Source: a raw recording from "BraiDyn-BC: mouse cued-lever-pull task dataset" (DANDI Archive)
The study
The collection pairs wide-field calcium imaging of mouse dorsal cortex with behavioural measurements over 15 sessions in which 25 water-restricted, head-fixed mice learned to pull a lever after a tone for water. The same mice were also imaged at rest and, under anaesthesia, during sensory stimulation.

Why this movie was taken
It is an awake resting-state recording after training day 15, with the mouse satiated, the lever free to pull, and no tones or rewards. Male VGluT1-Cre::Ai162 mouse VG1-GC#116, 122 days old; GCaMP6s in excitatory neurons reports population activity through intact skull, not single cells. Left panel: blue-excited fluorescence, fixed contrast. Right panel: blue minus violet dF/F, reducing blood-flow signals (some remain on vessels), against each pixel's 25th percentile in this clip, -4.2% (black) to +25.4% (white). Olfactory bulbs at top, visual cortex at bottom, left hemisphere on the left. Clip 0 to 59.4 s, 199 frames, about 0.3 s apart, each averaging 9 raw frames, so faster changes are blurred. Scale not recorded. Lever pulls at 3.3-3.5, 4.5, 4.9, 16.3, 16.8-17.3, 18.7-19.2, 20.8, 27.1-27.6 and 28.4-28.8 s; no licks detected. Excerpt not chosen for content.

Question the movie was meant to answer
How does activity across the dorsal cortex vary in an awake, untasked mouse, and how, if at all, does it relate to spontaneous movement?

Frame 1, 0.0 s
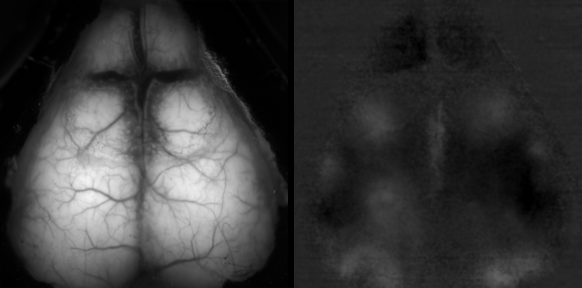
The dorsal cortex of this awake mouse is in a fairly quiet but already structured state. Its excitatory neurons carry GCaMP6s, which brightens when spiking and synaptic input let calcium in, so each pixel pools many cells and their processes, probably weighted toward the upper layers. Motor areas lie in front, somatosensory areas behind and lateral to them, retrosplenial cortex along the midline and visual cortex at the back. Long-range, callosal and thalamic connections couple these areas, while neuromodulators shift their shared excitability with arousal. With no tones or rewards, the recording asks how much activity arises internally and how much accompanies voluntary lever pulls, the first of which comes at 3.3 s.

For now, modest activity, only a few percent above each pixel's low reference, occupies frontal motor cortex and posterior, probably visual, cortex on both sides, with small lateral spots and a left-sided patch in parietal or somatosensory cortex. The roughly mirrored pattern fits commissural coupling or shared input. Lateral cortex, especially on the right, and the olfactory bulbs sit below reference, which suggests lower activity but does not prove inhibition. The midline strip follows the sagittal sinus, so it may be residual blood signal rather than medial cortical firing.

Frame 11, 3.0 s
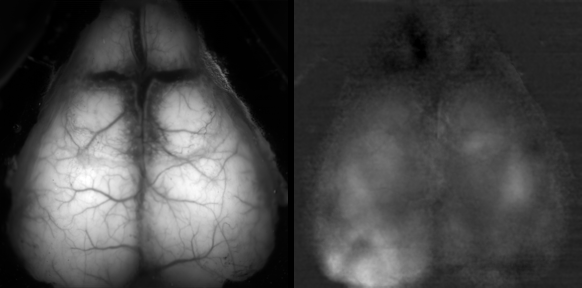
The cortex shifts from scattered local activity to a broad excitatory rise before the first recorded pull at 3.3 s. Until 0.9 s, frontal, left parietal and posterior visual patches persist and the right olfactory bulb brightens briefly; the posterior patches fade by 1.5 s, and a right visual patch returns alone at 1.8 s. Between 2.1 and 2.4 s, motor cortex strengthens on both sides, activity spreads into somatosensory and medial posterior areas, and left visual cortex lights up. By 3.0 s left visual cortex is strongest, with smaller peaks in lateral somatosensory cortex on both sides, while right visual cortex stays near reference.

The body-load sensor averages about twice its session mean over 2-4 s, after a quiet first 2 s, so whole-body movement accompanies this rise, though such coarse averages cannot say which came first. In other mice, motor cortex becomes active about 2 s before spontaneous limb movements (PMC9671502), so preparation remains possible alongside body feedback and arousal; whisking was not reported. The one-sided visual response shows that callosal coupling does not force the hemispheres to match, and may reflect right-eye input or an internally generated event. The brief darkening along the sagittal sinus and its tributary veins at 1.5 s strengthens the earlier blood-signal interpretation.

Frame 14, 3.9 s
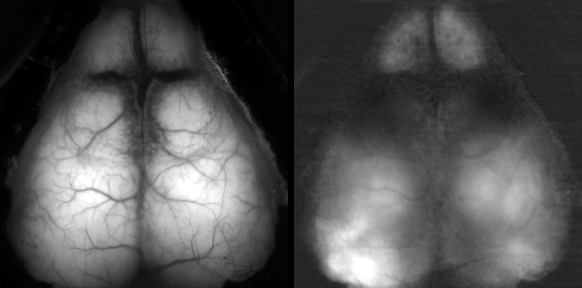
Around and after the first pull (3.3-3.5 s), activity moves toward posterior sensory cortex rather than rising everywhere. Somatosensory cortex strengthens on both sides by 3.6 s. On the right, a more medial patch, possibly trunk or hindlimb cortex, joins the earlier lateral one, which may be whisker cortex. Touch and proprioceptive feedback through the thalamus, plus whole-body movement or arousal, could drive this better than a one-paw command alone. Frontal motor cortex instead dims, especially laterally, so its earlier rise was brief; withdrawal of drive, local inhibition or imperfect blood correction could explain the fall.

Left visual cortex continues to brighten and the right follows weakly by 3.9 s, so the asymmetry is partly a difference in timing. Both olfactory bulbs also light up, the right slightly first, perhaps as mitral and tufted cells respond to sniffing, although breathing was not reported here. The midline flash at 3.3 s follows the sinus and its tributaries and vanishes by 3.6 s, fitting a vascular or brain-motion effect.

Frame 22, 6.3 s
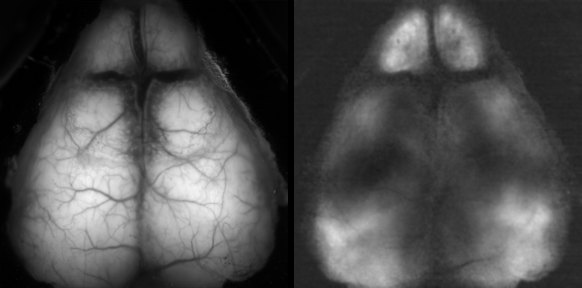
Somatosensory cortex stays active through the second and third pulls (4.5 and 4.9 s), then switches off abruptly. It strengthens on both sides by 4.2-4.8 s, while the peak moves from posterior left visual cortex into an oblique band along visual cortex's front edge, probably parietal and higher visual areas beside whisker cortex. A mirror-image band sharpens on the right by 5.4 s. These areas combine touch, body and visual signals, so movement feedback is plausible, but an internally travelling wave would also fit.

Between 5.4 and 6.0 s somatosensory activity collapses, and on the left it falls below reference by 6.3 s. GCaMP6s decays slowly, so excitatory drive probably dropped sharply; active inhibition or imperfect blood correction may deepen the dip. Frontolateral motor cortex rises on both sides without a logged pull or lick, so lever movement alone does not explain it. Visual activity persists and is now nearly symmetric. The olfactory bulbs remain active and brighten again, fitting sustained or renewed input.

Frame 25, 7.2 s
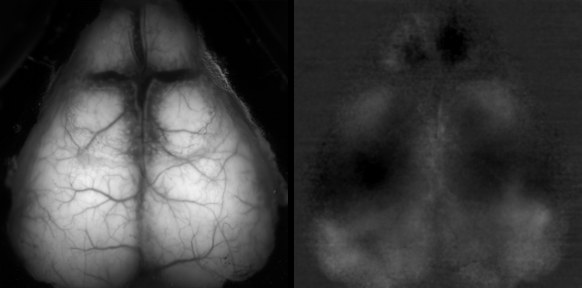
Excitatory drive is subsiding across the dorsal cortex about 2 s after the third pull, as body load falls back to its session average, but each region falls on its own schedule. Visual and parietal activity wanes on both sides, whereas frontolateral motor cortex brightens slightly at 6.6 s and fades mainly by 7.2 s. The somatosensory trough deepens on the left, appears clearly on the right by 6.6-6.9 s and spreads laterally. This bilateral spread suggests a shared loss of thalamocortical or arousal drive, perhaps with local inhibition, but the further deepening of the medial trough depends on blood correction: uncorrected fluorescence there hardly falls after 6.3 s.

The olfactory bulbs lose most of their signal within 0.3-0.6 s, the right falling further, and both have below-reference patches by 7.2 s. This is faster than the usual GCaMP6s half-decay of about 0.4-0.65 s in other transgenic mice (PMC4177405), yet uncorrected fluorescence falls just as far, so blood correction does not create it. An abrupt end of sniff-driven input to mitral and tufted cells is plausible, though breathing was not reported. Along the midline, a diffuse weak band emerges wider than the sinus; it could be medial motor and retrosplenial activity, but the thin bright line within it is probably vascular.

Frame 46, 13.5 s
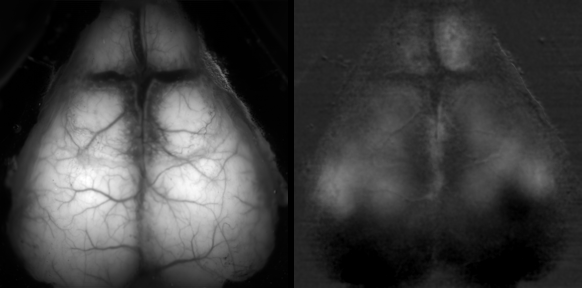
Without any logged pull, and with body load well below its session average, activity flickers in visual cortex and then switches abruptly to somatosensory cortex. Both visual areas brighten by 8.4 s and stay elevated to about 10 s; the left then flashes alone at 11.1 s, both lose most of their signal by 12.0 s, and both flash together at 12.3-12.6 s. Frontolateral motor cortex brightens briefly at 8.1 s and is quiet by 9.0 s. The somatosensory trough fills from its medial side: the dark zone is confined laterally by 10.2 s, medial patches rise by 11.4 s and lateral, probably whisker, cortex joins by 12.6 s.

Between 12.6 and 13.5 s visual cortex falls from about 16% above reference to below it on both sides, while lateral somatosensory cortex stays bright. Uncorrected fluorescence falls equally, so the exchange is not made by blood correction; it suggests a shared change in thalamic drive or behavioural state, perhaps with inhibition. The brain shifts slightly at 13.2-13.8 s, so whisking, face movement or another small action that the load sensor misses is plausible.

The right olfactory bulb recovers by 10.2 s, more strongly than the left. The midline band narrows onto the sinus and a tributary, so the persistent strip is mainly vascular.

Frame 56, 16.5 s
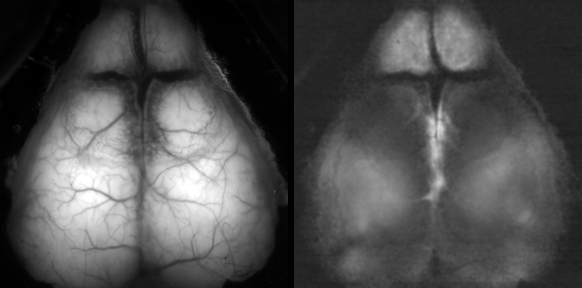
The dorsal cortex first quiets, then becomes active almost everywhere around the pull at 16.3 s. Somatosensory cortex fades on both sides from 14.1 to 15.9 s, consistent with falling drive and slow GCaMP6s decay. Right visual cortex recovers early, with a posterior patch peaking near 15.3-15.6 s, while the left stays below reference past 15.9 s. The visual areas can therefore leave a shared trough separately, through either eye-specific input or local circuits.

By 16.5 s, somatosensory and parietal cortex brighten on both sides, left visual cortex rebounds and both olfactory bulbs surge; frontal motor cortex rises less. Little build-up is visible in the cortex at 15.9 s, so the broad rise that began about 1 s before the first pull is not a consistent preparatory signal. Body load averages about four times its session mean over 16-18 s, so the pull belongs to a larger whole-body movement, and arousal, sniffing and body feedback probably combine. The sagittal sinus and its tributaries flash too, but the cortical rise is at least as large in uncorrected fluorescence and the implied blood-related change there is only about 1-2%, so most of it is probably neuronal. The sinus brightens without any visible in-plane brain shift, which fits a brief drop in light-absorbing venous blood.

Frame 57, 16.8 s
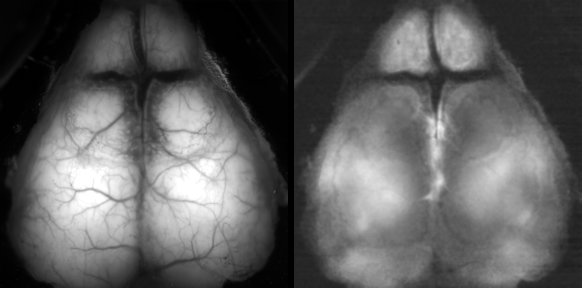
Excitatory activity is now building strongly through the cortex itself, between the 16.3 s pull and the longer one starting at about 16.8 s. Somatosensory cortex gains most, brightening on both sides from its medial, probably limb and trunk, part out to lateral face and whisker areas. Visual cortex also rises, as a posterior band on the left and a more lateral patch on the right. Frontal motor cortex follows more weakly, while medial motor and retrosplenial areas beside the midline stay comparatively dim.

The sagittal sinus and olfactory bulbs add little more while the cortex climbs by a further 5-9%, and uncorrected fluorescence climbs with it, so this gain is mostly neuronal. Slow GCaMP6s summation would let body feedback from the first pull and the surrounding whole-body movement keep accumulating, and arousal could recruit visual cortex too. Preparation for the second pull cannot be separated from these, because the pulls are only half a second apart.

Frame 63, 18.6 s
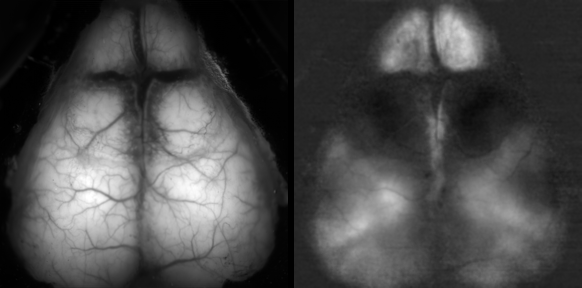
Sensory cortex reaches its peak during the long pull (16.8-17.3 s), and activity then contracts backward as motor cortex falls quiet. At 17.1 s somatosensory cortex is strongest on both sides, above all in a left medial patch that is probably limb, trunk or neighbouring parietal cortex. This fits body feedback adding to the earlier rise. From 17.4 s the cortex dims gradually, partly through slow GCaMP6s decay, leaving mirror-image oblique bands along the front of visual cortex by 18.3-18.6 s. Similar bands followed the first pulls, so a late parietal and higher visual stage may recur after movement.

Frontal motor cortex declines fastest and drops below reference on both sides by 18.6 s, just before the pull at 18.7 s. No broad preparatory rise is therefore evident, although a small or deep motor population could still drive that pull. Uncorrected fluorescence falls by the same amount, so lost drive or inhibition explains this dip better than a blood-correction error. The right olfactory bulb brightens further to 18.0 s while the left only dims, and both are falling by 18.6 s, so the bulbs do not simply follow the cortex.

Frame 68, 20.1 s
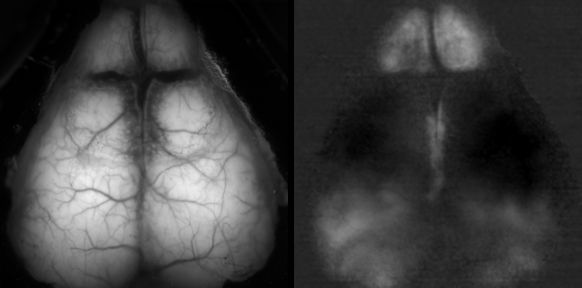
This pull (18.7-19.2 s) comes and goes without the broad sensory surge that followed the one at 16.3 s, so pulling a free lever does not reliably recruit the dorsal cortex. Body load averages about twice its session mean over 18-20 s, roughly half that of the preceding 2 s, so how much of the body moves, and how recently the cortex was active, probably sets the response. The parietal-visual bands wane from their medial ends, leaving lateral peaks by 19.5 s. Only a weak left medial motor patch appears at 19.2-19.5 s, perhaps related to the pull, but the sinus dims beside it, so a residual vascular effect is possible.

From 19.8 s the frontal trough deepens and extends back into lateral somatosensory cortex on both sides, further on the right, resembling the post-pull collapse at 5.4-6.3 s, while posterior visual patches persist. Uncorrected fluorescence falls much less in lateral somatosensory cortex, so returning blood volume and its correction make up most of this spread, and lost thalamic or arousal drive is only a partial explanation. The olfactory bulbs brighten to 19.5 s, then fall steeply in uncorrected fluorescence as well, so their drop more likely marks the end of sniff-driven input.

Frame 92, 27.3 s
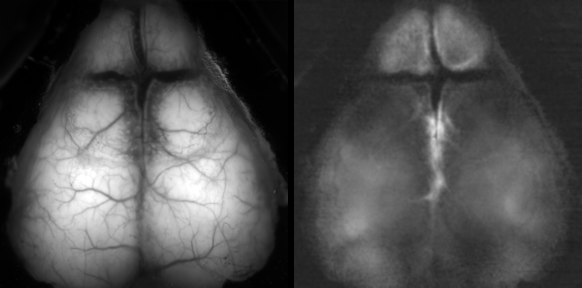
The cortex sinks into a low, shifting state after the 20.8 s pull, then becomes broadly active with the pull at 27.1-27.6 s. By 21.3 s the frontal trough has largely filled, but no broad surge follows and visual activity fades by 22.5 s. Somatosensory cortex dips again on both sides at 23.7 s, more extensively on the right, then recovers weakly from its lateral part by 24.9 s. At 26.1 s weak frontal motor activity accompanies paired bands diverging behind the midline strip, probably retrosplenial cortex, showing that internally organised patterns arise without a logged pull.

By 27.3 s somatosensory and parietal cortex and both olfactory bulbs brighten. Body load separates the pulls: it is about 4 and 3 times its session mean in the 2 s around the surges at 16.3 and 27.1 s, about twice the mean and falling at 18.7 s, and only average at 20.8 s. Whole-body movement, with its feedback and arousal, therefore matters more than lever displacement, and starting a bout after a pause may add to it. The sinus and its tributaries also flash, but uncorrected cortical fluorescence rises by at least as much as the corrected signal and the implied blood-related change is only 1-2%, so most of this rise is probably neuronal.

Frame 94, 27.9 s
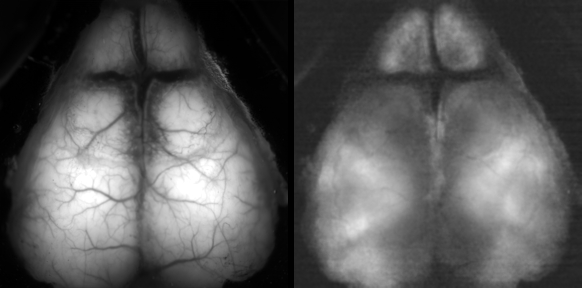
Excitatory activity surges through somatosensory and parietal cortex on both sides as the long pull (27.1-27.6 s) ends, and it is still climbing at 27.9 s. The medial, probably limb and trunk, territory fills in along with lateral face or whisker cortex and the parietal patches at the front of visual cortex. Posterior visual cortex also rises, more on the left, whereas frontal motor cortex gains modestly and medial motor and retrosplenial areas stay dim. This repeats the 16.8-17.1 s pattern, again with strong whole-body movement: touch and proprioceptive input, amplified by arousal and summed by slow GCaMP6s, would drive both hemispheres after a long pause.

The sagittal sinus flash fades while the cortex keeps brightening, so the two have different sources. Flashes like those at 3.3 and 16.5 s come with no sudden in-plane brain shift, so a brief change in venous blood at bout onset is more likely than sideways motion. The olfactory bulbs stay high, perhaps from continued sniffing.

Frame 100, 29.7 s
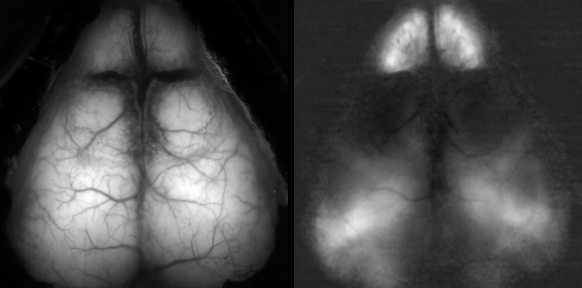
The sensory surge peaks around the pull at 28.4-28.8 s, then moves backward as motor cortex goes quiet. Right medial somatosensory cortex, probably limb and trunk territory, strengthens from 28.2 s and is brightest at 28.5-28.8 s. Body load over 28-30 s is nearly five times its session mean, the highest of the clip. Since the rise begins before the pull, continuing feedback from the body, posture or arousal must contribute. The left led at 17.1 s, so a fixed pulling paw would not by itself explain which side dominates.

By 29.1 s the peak shifts toward the lateral end of the right oblique parietal-visual band, and mirrored bands outlast the rest of somatosensory cortex to 29.7 s. This repetition supports a late parietal and higher visual stage after movement bouts, though its cause remains unknown.

Frontal motor cortex dims from 28.5 s, left first, and both sides are at or just below reference by 29.4 s. The sinus and its tributaries darken too, but uncorrected frontal fluorescence falls as much as the corrected signal, so the frontal dip is not made by blood correction and probably reflects lost drive or inhibition. The olfactory bulbs keep brightening, possibly with sniffing, so the loss is not global.

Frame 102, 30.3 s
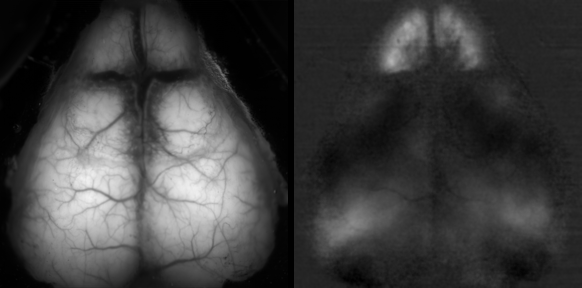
Excitatory drive withdraws from most of the dorsal cortex about 1.5 s after the last pull, as body load drops to below its session average. The parietal-visual bands wane from their medial ends, as they did near 19.5 s, leaving lateral peaks by 30.3 s, the left one stronger. Meanwhile the frontal trough moves backward and outward into lateral somatosensory cortex on both sides, while frontolateral motor cortex starts a faint recovery, clearer on the right. Similar troughs followed the earlier bouts, so a bilateral rebound after movement may recur. About half of the lateral somatosensory fall is present in uncorrected fluorescence, which fits falling arousal, thalamic input or local inhibition; the rest comes from returning blood volume and its correction.

Unlike those episodes, posterior visual cortex does not persist: it fades by 30.0 s and falls below reference on both sides by 30.3 s. Visual cortex therefore has no fixed place in the post-bout sequence. The reference is each pixel's 25th percentile rather than silence, so decay of earlier calcium can also carry a region slightly below it.

The olfactory bulbs dim too, mainly medially and more on the right, and equally in uncorrected fluorescence, so loss of sniff-driven input is plausible.

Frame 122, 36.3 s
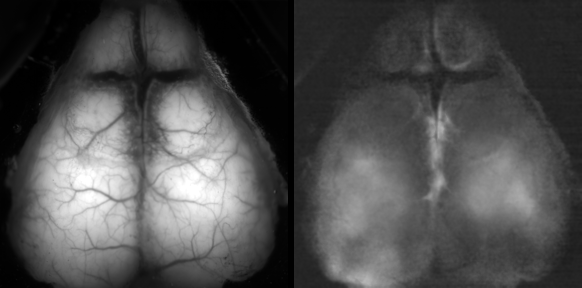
Without a logged pull, activity passes from frontolateral motor cortex to visual cortex, then back to somatosensory cortex. Frontolateral motor cortex rises on both sides to a peak at 31.2 s, as it did after the first bout, and is gone by 31.8 s. Left visual cortex recovers strongly, reaching about 24% at 32.1 s, while the right stays near reference until about 33 s, again favouring eye-specific input or local circuits. Lateral somatosensory cortex is deepest below reference at 32.4 s, especially on the left, then refills from a right medial patch by 34.2 s, the medial-first recovery seen near 11 s.

At 36.3 s somatosensory and parietal cortex brighten on both sides and the sinus flashes, much as at bout onsets. Body load, quiet over 30-36 s, rises to about 1.4 times its session mean over 36-38 s, so a modest body movement without a logged pull probably accompanies this rise; a pull is not required. The olfactory bulbs, mostly quiet since 33.3 s, brighten mainly along their edges, where blood or slight motion could contribute. Uncorrected cortical fluorescence rises with the corrected signal, and the right patch was already active, so the cortical rise is probably mostly neuronal.

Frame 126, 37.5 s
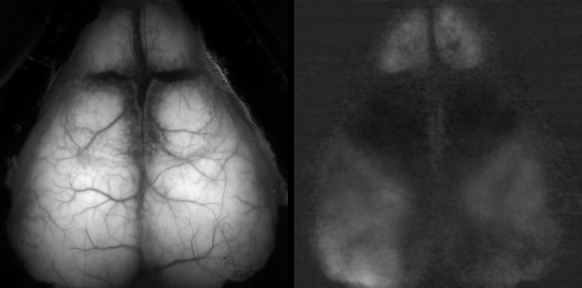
Sensory cortex peaks within about 0.3 s and then loses drive on both sides, while motor cortex falls quiet, repeating the bout sequence at about half strength with no logged pull. At 36.6 s somatosensory and parietal cortex are strongest, including a small left focus, perhaps limb cortex, although the sinus flash has already gone, so most of this rise is probably neuronal. Frontal motor cortex dims by 36.9 s and both sides are at or below reference by 37.2 s, about 1 s after the surge rather than the roughly 2 s seen after the 16.3 and 27.1 s bouts. Body load over 36-38 s is only about a third of that in those bouts, so a smaller, briefer movement or arousal pulse could explain the weaker, shorter course, with lost drive or inhibition producing the trough.

By 37.5 s faint parietal patches remain and posterior left visual cortex is the most active cortical area, while the right stays weak.

The olfactory bulbs brighten as whole structures, peaking near 36.9-37.2 s after the cortex, which fits sniffing-driven input.

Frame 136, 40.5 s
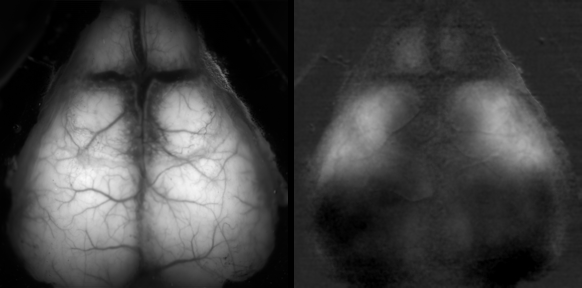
The cortex passes through a quiet, patchy state and then switches to a strong frontolateral mode, again without a logged pull or lick. By 38.4 s the sensory patches and frontal trough have mostly levelled out. At 39.0 s weak paired retrosplenial bands diverge behind the midline, and right visual cortex is active while the left is below reference; at 39.3 s both visual areas flash, the right more strongly, and by 39.6 s both are already fading.

Within the next 0.3 s, frontolateral motor cortex brightens on both sides. By 40.5 s it forms a strong band reaching back into anterolateral, probably mouth and forelimb, somatosensory cortex. Body load is among the lowest of the clip, so gross body movement does not explain it. The brain nevertheless shifts slightly along the head axis as the band appears, so chewing, whisking or another small orofacial movement, which was not reported, could drive it; an internal state switch is also possible. Frontolateral activity followed the surges at 3.3 and 27.1 s too, so it may be a recurring late stage.

Posterior somatosensory and visual cortex meanwhile lie below reference. The visual drop, from the flash to below reference within about 0.6 s, is equally large in uncorrected fluorescence, so lost drive or inhibition is more likely than correction error. Correction does enlarge the frontolateral rise somewhat.

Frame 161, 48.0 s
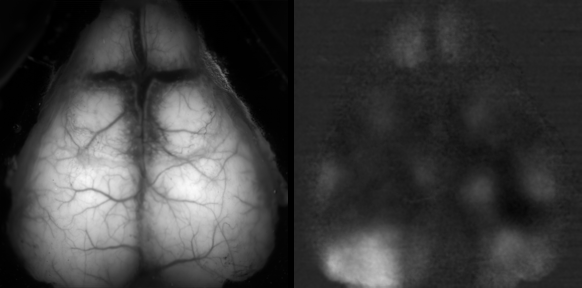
With no logged pull, and body load at about half its session mean, the cortex alternates between a frontolateral motor-anterolateral sensory state and a quieter, patchy one. Frontolateral activity persists at 41.7 s, is gone by 42.6 s, and returns on both sides from 45.0 s, peaking at 45.9-46.2 s. Only weak somatosensory activity is visible before this return, so a strong sensory surge may not be needed, which weakens my late-stage idea. The brain again shifts slightly at 46.2-46.8 s, fitting a small unlogged movement, perhaps orofacial, though an internal switch remains possible.

Visual cortex flashes nearly symmetrically at 41.7 s around a somatosensory trough, but mainly on the left at 45.6 and 48.0 s, falling below reference on both sides between these; each flash loses most of its signal within about 0.6 s. Visual cortex can therefore join or leave the frontolateral state, and its hemispheres couple only intermittently. The olfactory bulbs brighten to about 10% at 43.5 s while the cortex is quiet, then drop below reference as frontolateral cortex rises, so bulb and cortical activity are not locked together.

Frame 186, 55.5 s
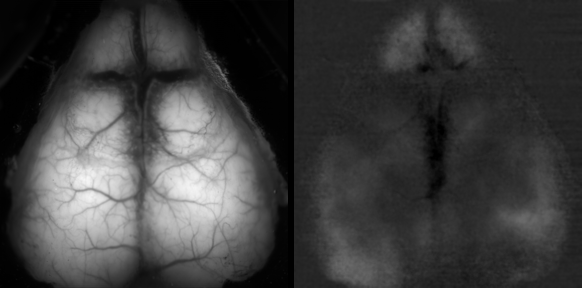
Without a logged pull, the cortex exchanges visual for somatosensory activity and then drifts through weak, uneven states. By 49.2 s left visual cortex has lost its strong signal, somatosensory cortex is weakly active on both sides, more on the left, and frontal motor cortex is below reference on both sides. This sensory-motor contrast resembles the earlier post-bout stage, but no strong surge is visible here and body load stays below its session mean, so the frontal trough may need only a modest sensory rise or a change in state.

By 51.6 s frontal motor cortex recovers on both sides, while left somatosensory activity shifts toward lateral, perhaps whisker, cortex by 53.1 s. The visual areas stay uncoupled: the right holds a posterior patch that is strongest near 51.6 s while the left is below reference, then falls well below reference at 54.3 s; the left rebounds by 55.5 s. A right lateral parietal focus lights up at 54.9-55.2 s, stronger than its left counterpart.

The sinus and its tributaries darken for several seconds, unlike the brief flashes at bout onset, suggesting slow, perhaps arousal-linked, venous change. The olfactory bulbs fall with them but recover by 55.5 s while the sinus stays dark, so renewed bulb input is plausible.

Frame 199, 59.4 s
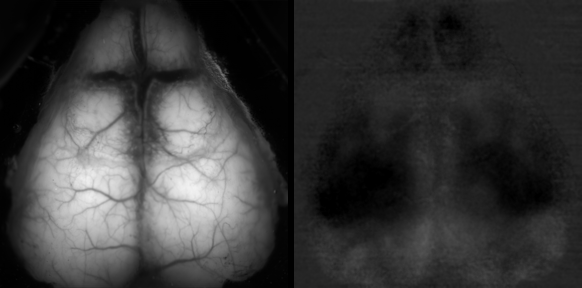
The cortex passes through a fast version of the post-movement sequence without a logged pull. Somatosensory cortex first drops below reference on both sides at 56.1 s. Medial motor cortex brightens on both sides at 56.7 s, somewhat more on the right, then activity shifts to lateral somatosensory patches as the midline areas dim by 57.6 s.

At 57.9 s frontal, medial motor, somatosensory and parietal cortex rise together within one 0.3 s step, while the olfactory bulbs are still at or below reference. By 58.2 s frontal cortex is already fading, visual cortex falls, more on the right, and the bulbs brighten, peaking at 58.5 s. The bulbs therefore follow the cortex by about 0.3-0.6 s, as a sniff within an arousal pulse might. Body load stays below its session mean, so no large movement accompanies this. Uncorrected fluorescence rises and falls by the same amount, and the implied blood-related change is only about 1%, so the pulse is probably neuronal although it ends quickly for GCaMP6s.

Frontal motor cortex is then below reference with lateral parietal-visual patches active at 58.8 s, and the trough moves back into somatosensory cortex by 59.1-59.4 s, deeper on the left and present in uncorrected fluorescence, as visual and retrosplenial areas stay weakly active. This order followed several pull bouts, so pulls may engage an intrinsic or arousal-linked sequence that does not require them.

